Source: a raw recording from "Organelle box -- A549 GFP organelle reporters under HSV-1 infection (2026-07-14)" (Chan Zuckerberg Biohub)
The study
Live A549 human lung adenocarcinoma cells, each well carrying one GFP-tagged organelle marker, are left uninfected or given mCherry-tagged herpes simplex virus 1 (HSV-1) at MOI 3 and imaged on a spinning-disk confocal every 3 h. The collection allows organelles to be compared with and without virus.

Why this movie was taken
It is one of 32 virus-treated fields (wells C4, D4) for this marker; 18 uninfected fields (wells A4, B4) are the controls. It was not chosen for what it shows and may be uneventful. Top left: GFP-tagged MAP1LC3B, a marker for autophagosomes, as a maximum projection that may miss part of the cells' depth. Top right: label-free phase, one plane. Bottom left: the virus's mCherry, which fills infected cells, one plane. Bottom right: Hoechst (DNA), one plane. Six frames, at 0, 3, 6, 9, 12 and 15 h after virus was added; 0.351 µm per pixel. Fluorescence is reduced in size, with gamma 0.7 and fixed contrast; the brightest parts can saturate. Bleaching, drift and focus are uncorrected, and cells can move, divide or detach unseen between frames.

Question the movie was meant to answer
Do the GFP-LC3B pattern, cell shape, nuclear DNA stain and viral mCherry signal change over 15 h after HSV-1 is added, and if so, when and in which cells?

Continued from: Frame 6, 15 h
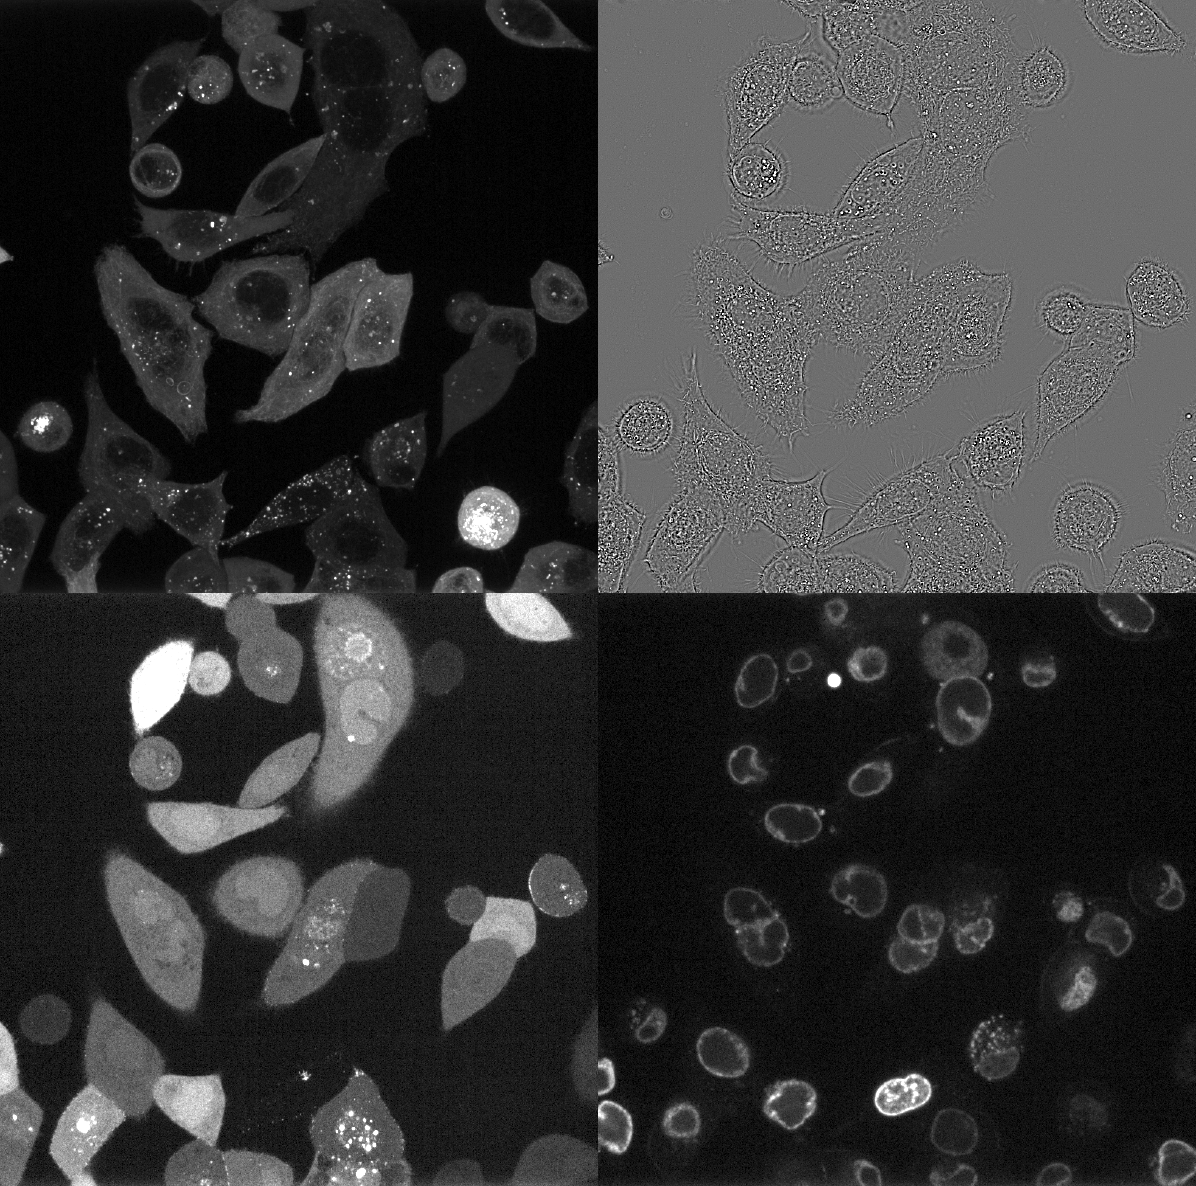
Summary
HSV-1 expresses its genes in the host nucleus and remodels it, while LC3B marks autophagosomes, whose number depends on both formation and clearance. At 0 h no cell had detectable mCherry, and LC3B already varied widely between cells. Viral expression was barely visible in two cells at 3 h, spread unevenly by 6 h, reached most cells by 9 h, and was still appearing in late responders at 15 h. In other work, HSV-1 reporter onset varies by more than 3 h between cells infected together (PMC5671993); secondary infection could add to that spread.

Adhesion changed before most cells became mCherry-positive: cell cover fell from 62% to 42% of the field by 6 h, then nearly held, and some cells spread again by 9 h. From 6 h, Hoechst withdrew to nuclear rims and clumps, and by 15 h mCherry filled several Hoechst-poor spaces, consistent with replication compartments displacing chromatin, as described elsewhere (PMC6832731). Bright LC3B puncta dropped by 3 h, about doubled by 9 h, then declined by 15 h, with wide differences between cells. Some neighbours probably fused, the first by 6 h.

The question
The movie answers largely yes, but the features do not change together. mCherry rises clearly from 3 to 15 h, in most cells by 9 h. Contraction begins at 3 h, often without detectable mCherry, and is partly reversible. Nuclear DNA staining changes from 6 h, sometimes before the reporter shows, and is clear at 9–15 h. LC3B differs by cell: the central body and mid-colony cell lose puncta as mCherry increases, while the fibrous cell rounds up full of puncta without visible mCherry.

Three uninfected fields spread instead of contracting and show almost no Hoechst rims, and two other infected fields repeat both changes. The rise in bright puncta from 3 to 9 h also recurs only with virus, but the 0–3 h drop occurs in two of three uninfected fields. From 9 to 15 h mean GFP falls about 20% with virus and 2–8% without, so bleaching alone does not explain it. Puncta counts cannot separate altered formation from altered clearance.

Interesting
1. The large upper cell has one evident nucleus at 3 h and two at 6 h, when its lower neighbour is no longer separate. The lower nucleus is already largely emptied of Hoechst then; the upper develops only a small hole, visible from 9 h and ringed by mCherry at 15 h. Fusion may have joined nuclei at different infection stages. Fusion is likely, staging less certain. Frequent imaging with membrane dye and ICP8 staining would test both.

2. Several puncta-rich cells stay mCherry-negative or nearly so. The spindle cell has only mCherry specks, mostly along its margin, and a nucleus already bright at 3 h that becomes brighter and more clumped by 12–15 h. These could be abortive infections, infections not yet reporting, stressed uninfected cells or dying cells. The pattern is moderately sure, the cause unknown. ICP4 staining, viability dye and bafilomycin flux assays, with ICP34.5-mutant virus, would help.

3. The left merged body contains one GFP-LC3B ring at 12 h and two at 15 h, about 3–5 µm across. They could be swollen amphisomes or LC3B on single-membrane vacuoles. The rings are fairly clear, their identity a guess. LAMP1 staining, electron microscopy and ATG13 or ATG16L1 loss would distinguish these.

